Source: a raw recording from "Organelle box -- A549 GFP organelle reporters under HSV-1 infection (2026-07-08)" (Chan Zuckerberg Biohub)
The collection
Live A549 human lung adenocarcinoma cells, each well carrying one GFP-tagged organelle marker, were filmed uninfected or with mCherry-tagged herpes simplex virus 1 (HSV-1) at MOI 3, on an Andor Dragonfly spinning-disk confocal. With this marker there are 32 infected fields (wells B3, C3) and 18 uninfected fields (wells A3, D3).

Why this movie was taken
It is one infected field of many, not chosen for what it shows. Top left: GFP-tagged TOMM70, mitochondrial outer membrane, a maximum projection that may not span the cells' whole depth. Top right: label-free phase reconstructed from brightfield, one plane. Bottom left: the virus's mCherry, which fills infected cells, one plane. Bottom right: Hoechst (DNA), one plane. Seven frames, at 0, 3, 6, 9, 12, 15 and 18 h after virus was added; 0.351 µm per pixel. Fluorescence is shown at gamma 0.7 with fixed contrast, and the brightest parts can saturate. Bleaching, drift and focus are uncorrected. Cells can move, divide or detach unseen between frames, and fields of one well may overlap.

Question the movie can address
What, if anything, happens to the mitochondria, cell shape, nuclei and viral mCherry signal over 18 h after virus is added, and does it differ from uninfected fields?

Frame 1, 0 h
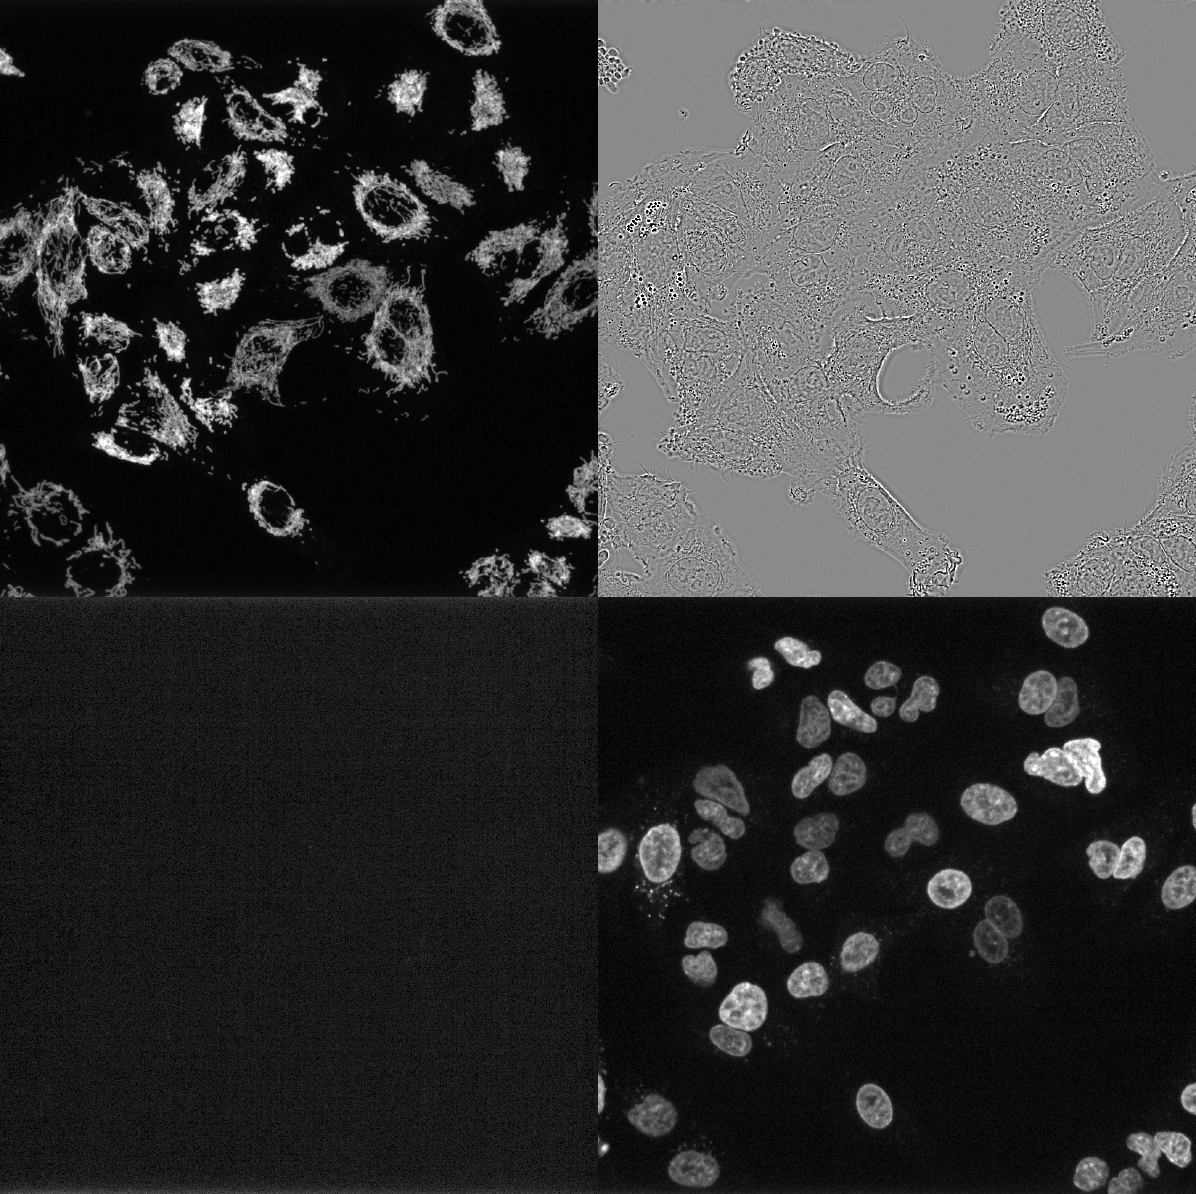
These A549 lung epithelial cells are at the start of an HSV-1 infection, with no detectable viral gene expression yet. TOMM70 is an outer-membrane receptor that helps bring proteins into mitochondria and, in other work, also links them to antiviral signalling through MAVS, so its GFP tag outlines the organelle's shape. That shape normally reflects a balance of fusion, fission and transport along microtubules. Here most cells keep mitochondria around the nucleus. Some spread long tubules toward the periphery, while others hold dense, short clusters, so the population is varied before the virus can have reshaped it.

The cells lie flat in cohesive islands with thin, spread margins, and many carry refractile vesicles or droplets, most abundant near some island edges. Nuclei are mostly smooth ovals, some lobed or paired, with textured chromatin and dark regions that are probably nucleoli. The Hoechst-positive specks around a few nuclei are of uncertain origin.

HSV-1 is known to deliver its genome through nuclear pores, then express genes in a cascade and replicate DNA in the nucleus. mCherry should report cells where viral expression has begun; its absence here cannot show which cells have taken up virus. The experiment asks whether infection then changes mitochondria, chromatin and adhesion.

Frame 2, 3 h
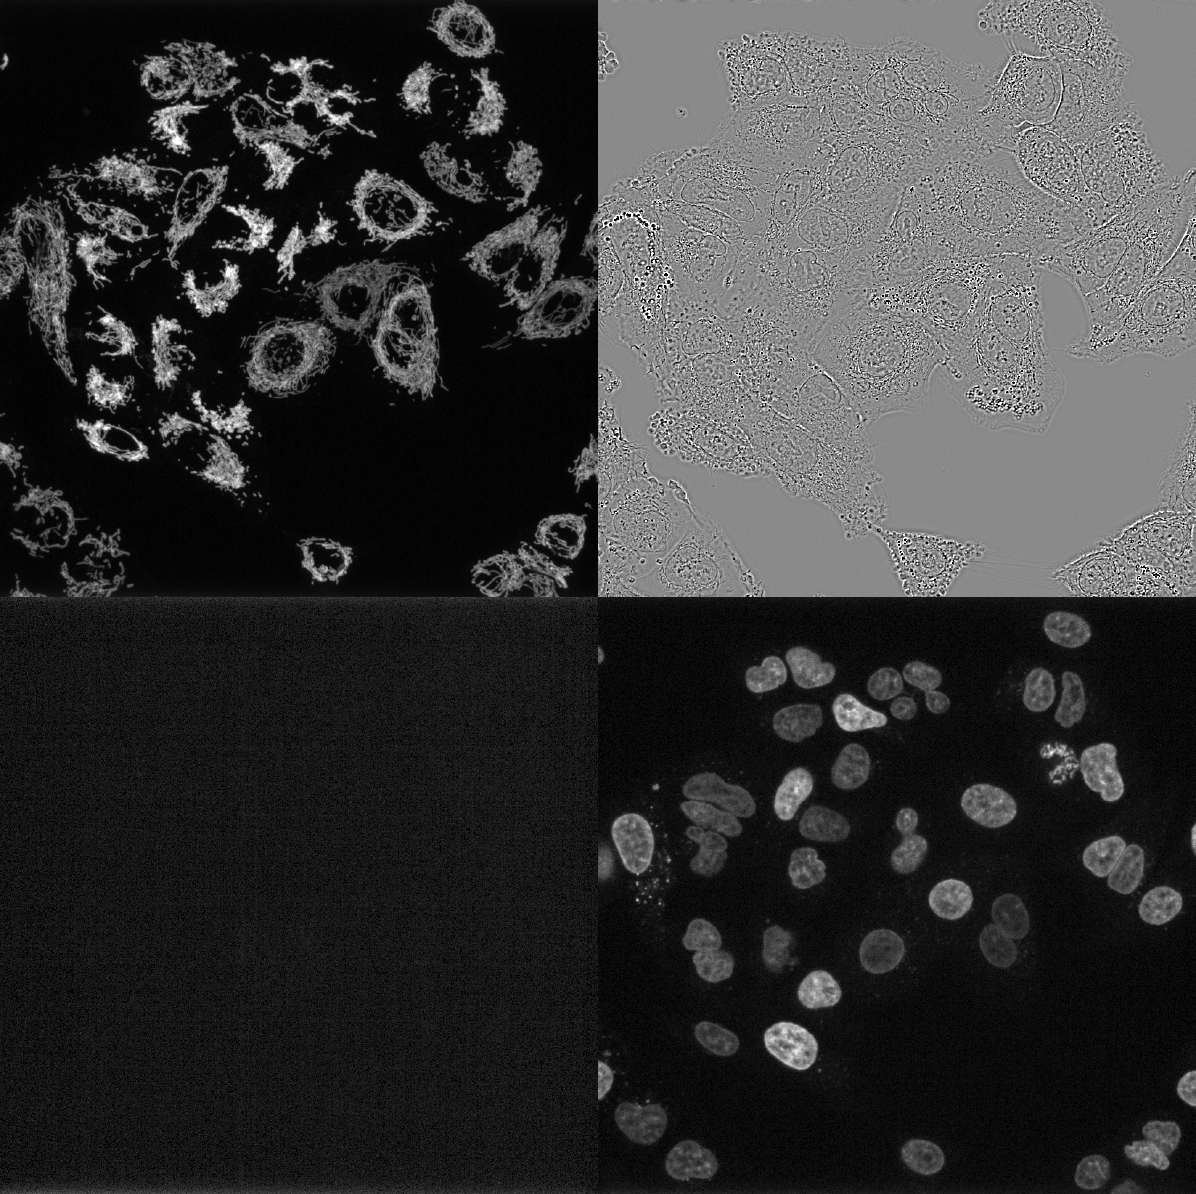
The cells are still migrating and remodelling with no detectable viral expression. mCherry remains at background, so uptake and immediate-early expression, known to begin within the first hours, could be under way unseen.

Cells at the island's free edge move most. The elongated cell at its lower tip shortens into a triangle and keeps only a narrow contact with its neighbours. A tailed cell beside the gap broadens, and its mitochondria regroup in a ring around the nucleus. In several other cells, TOMM70 resolves into longer, separate tubules where clusters were compact. Fusion, or spreading along microtubules as cells flatten, could explain this, though sharper focus may contribute. It argues against early widespread fragmentation, and recovery from handling is as plausible a cause as virus.

In one cell of the upper right island, DNA is now in bright clumps within a sharply outlined cell. This may be chromosome condensation entering mitosis or a dying nucleus; the next frame may decide. Other nuclei stay intact.

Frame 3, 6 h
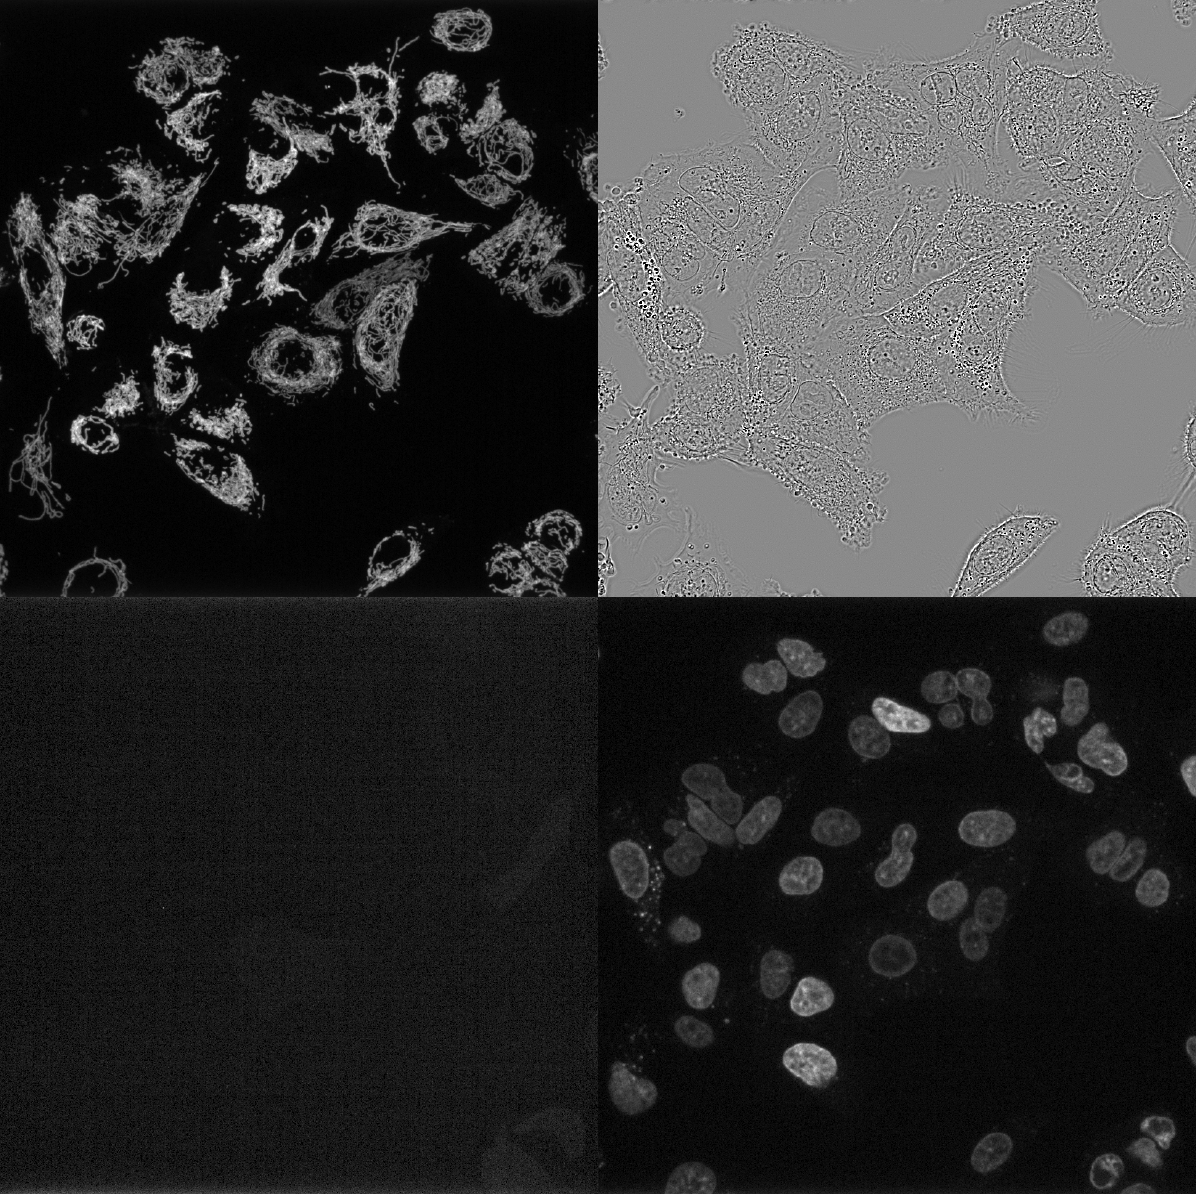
Viral gene expression is now detectable in a few cells. Faint mCherry fills the cluster at the lower right corner and an elongated cell at the right edge of the main island, and a trace fills the large cell at the island's lower edge; most cells remain at background. In other HSV-1 work onset varied between cells by more than 3 h under a common protocol (PMC5671993), so this unevenness is expected.

In the lower right cluster, nuclei that were evenly textured at 3 h now have Hoechst concentrated at the rim around dark interiors, and the large cell's nucleus is starting to show the same rim. Growing viral replication compartments are known to push host chromatin outward like this (PMC6832731), so these cells have probably entered that phase while mCherry is still faint. Their mitochondria remain tubular, so nuclear remodelling comes before obvious fragmentation.

Elsewhere TOMM70 shows longer, separated tubules, extending into the drawn-out process of one central cell. With mCherry undetected there, ordinary spreading and fusion remain likely. The triangular cell has become a spindle and lost its island contact.

The clumped DNA is gone, and two small, irregular nuclei lie in its place, joined by a thin thread of DNA. A chromatin bridge of this kind is left by imperfect separation of sister chromosomes, so this cell very probably went through mitosis rather than death.

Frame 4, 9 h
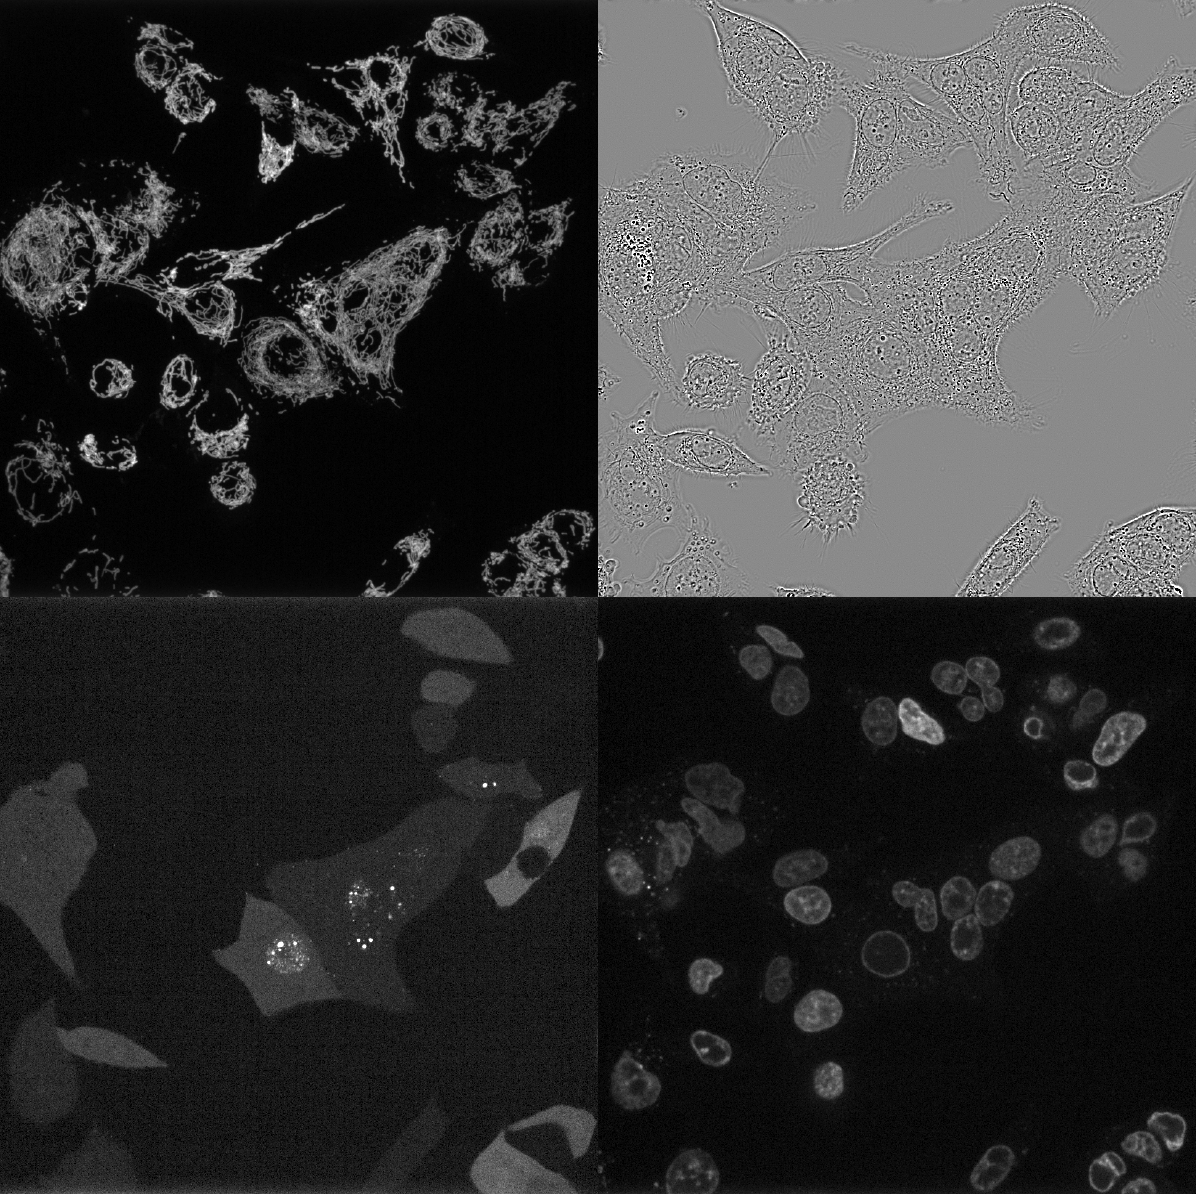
Viral expression has spread to many cells, and HSV-1 now appears to be joining neighbours together. In the main island, mCherry fills one continuous area around about six nuclei, and mitochondrial networks that were separate at 6 h, some dim and some bright in TOMM70, now form a largely even shared web with nuclear gaps. Evening out of the marker argues for mixing rather than overlap in the projection. This is probably a syncytium: viral glycoproteins on infected cells can fuse adjacent membranes.

The neighbouring large cell carries about twice as much mCherry, and the Hoechst rim that was forming in its nucleus is now thin and complete, consistent with advanced replication compartments. Bright mCherry spots lie over this nucleus and several in the fused area; their identity is unknown. Mitochondria there remain long tubules, so fragmentation still lags behind nuclear change.

Several mCherry-negative cells have rounded up on spiky retraction fibres, and the main island is splitting: a cell-free gap of roughly 1,500 µm² has opened through its centre. Undetected infection, stress or mitosis could explain the rounding.

The two daughter nuclei that were linked by DNA at 6 h now have marginated chromatin and mCherry, so a recent division did not keep this pair from becoming productively infected.

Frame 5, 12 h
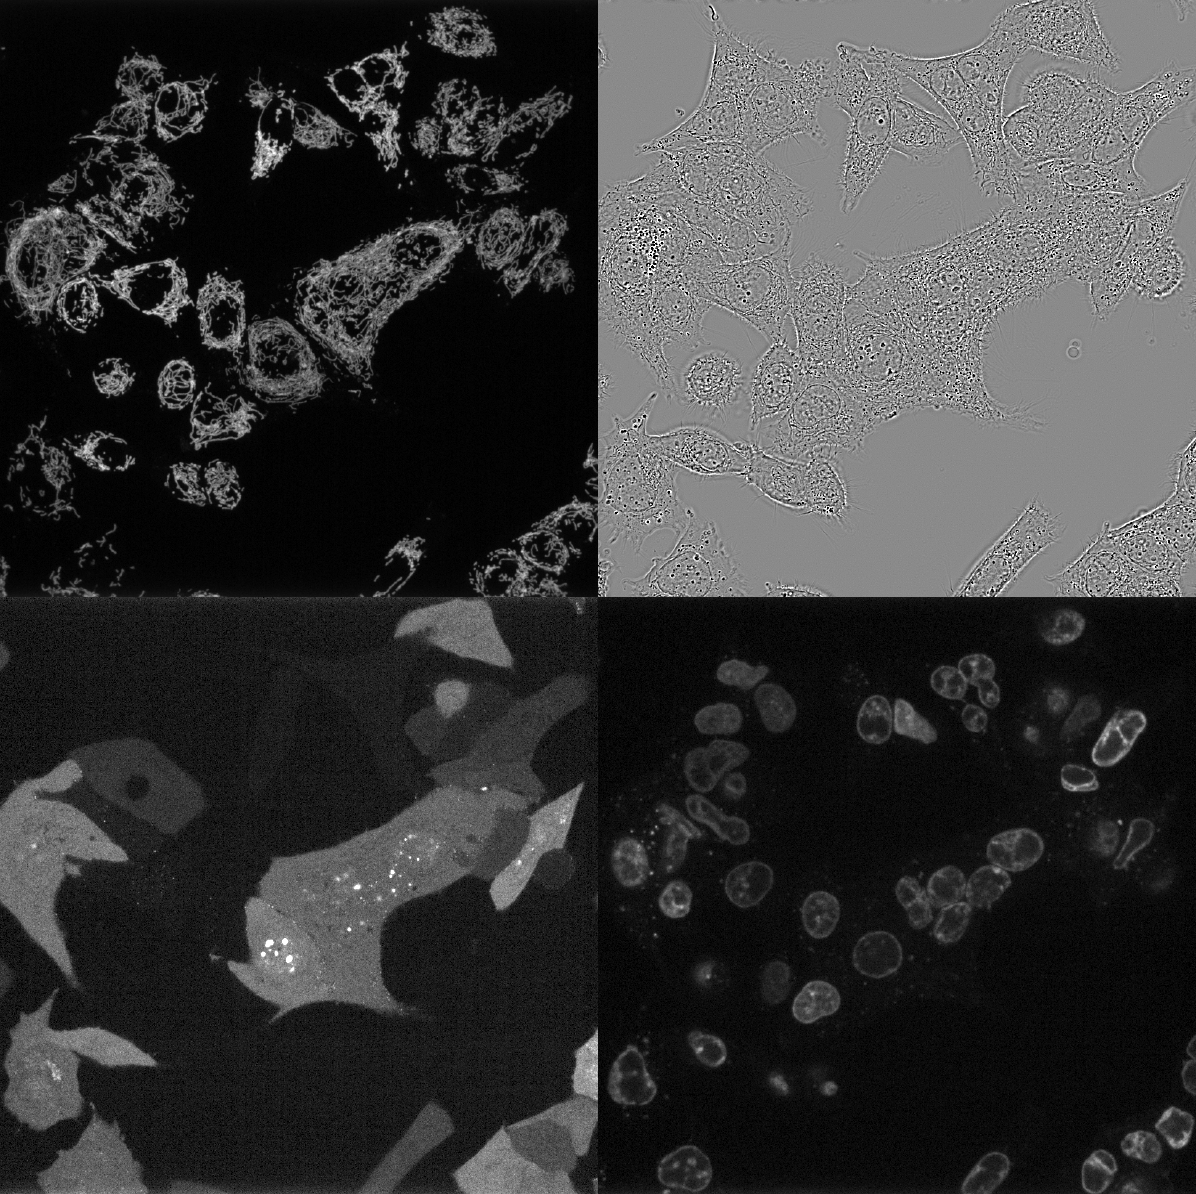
Infection is moving into its later phase in the cells that lit up first, while other cells are only now switching on viral genes. mCherry has risen sharply in the probable syncytium, filling it evenly up to sharp borders with dimmer neighbours, which supports a shared cytoplasm. More of its nuclei now show chromatin pressed into rims. The large adjacent cell nearly matches its mCherry level but keeps part of its border and its own mitochondrial ring, so complete fusion is unproven. Over that cell's nucleus, many small mCherry spots have given way to a few larger ones, probably by growth or merging of viral protein assemblies.

Mitochondria remain mostly tubular, even where mCherry is strong.

One rounded, mCherry-negative cell has apparently become two, with paired mitochondrial networks and DNA masses, so mitosis probably explains its rounding. Some mCherry-negative cells beside the syncytium have spread and regained contacts, but the central gap has widened slightly, to about 1,900 µm², so the island remains split. Cells bordering the gap are thus still retracting or failing to close it, with little or no mCherry in some of them.

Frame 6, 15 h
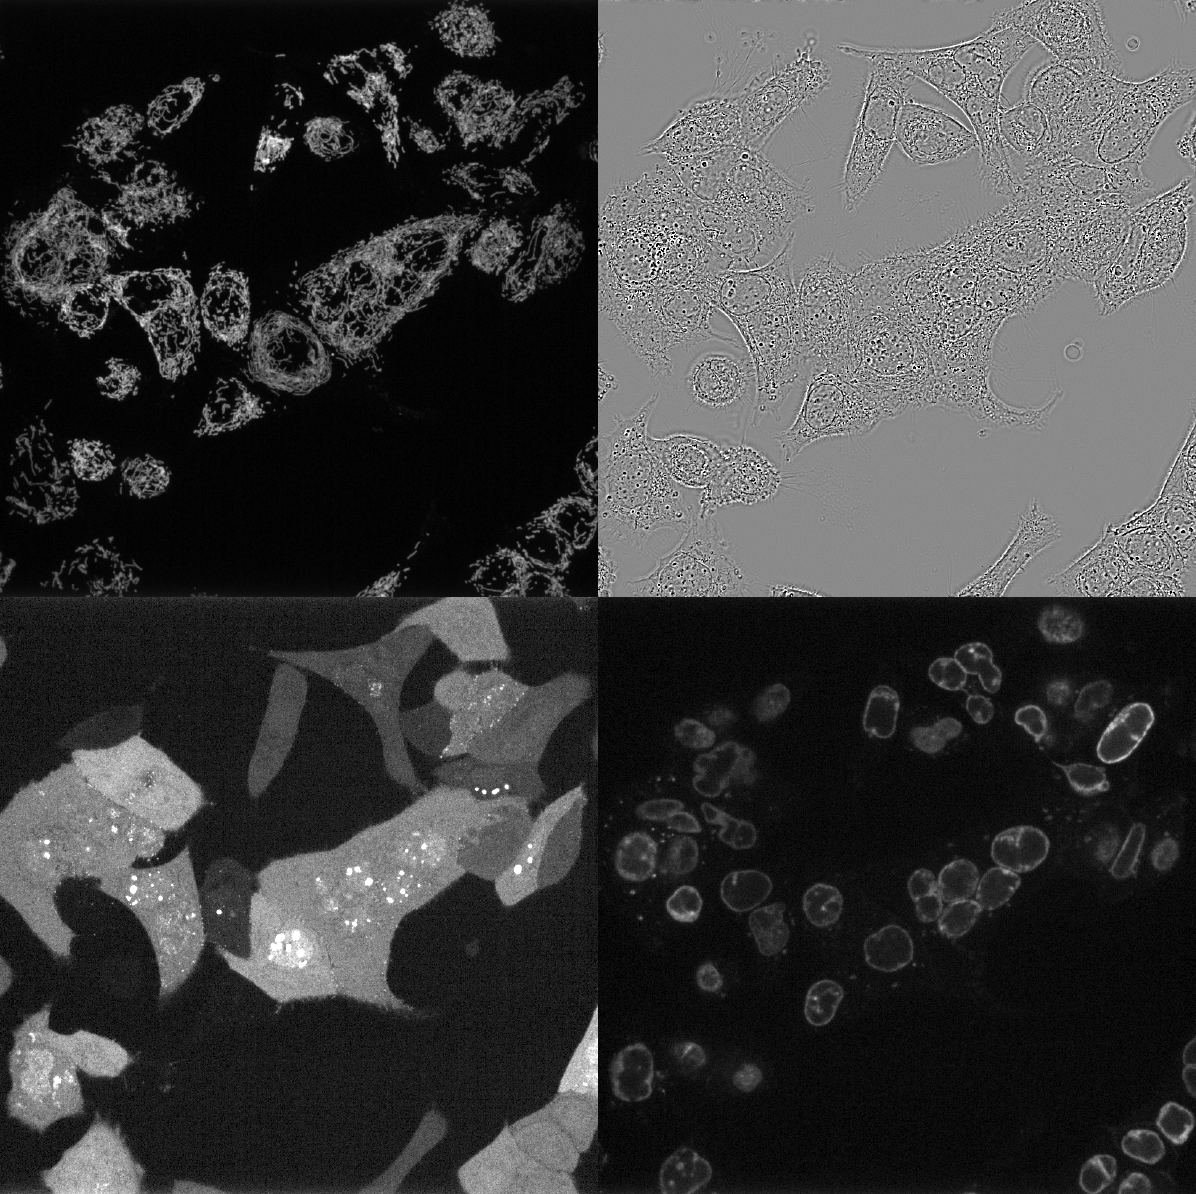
Viral expression is rising in the second wave of cells, and a second probable syncytium may be forming. The dim mCherry-positive cell at the right edge of the left island has brightened about eightfold since 12 h and is now among the field's brightest. Below it, a cell with at most a trace of mCherry at 12 h now carries strong signal and large spots, with two nuclei and mitochondrial networks, separate at 12 h, now adjoining. Its mCherry seems continuous with the infected cell to the left. Fusion could have delivered viral proteins, although fast local expression is also possible.

In the first syncytium, mCherry spots enlarge over several nuclei and chromatin thins to rims, consistent with expanding replication compartments; most measurable nuclei in the field are now rimmed. Its mitochondria stay long, but in many other cells, including the lower right cluster, the left island's bright cell and the uppermost cells, they look shorter and more separate, a first widespread shift probably toward fission.

The rounded cell left of the main island and the triangular cell below it now have rimmed nuclei and only a trace of mCherry, so nuclear remodelling accompanies the earliest detectable expression. The 12 h daughter pair no longer resolves clearly as two cells, so completed division is less certain.

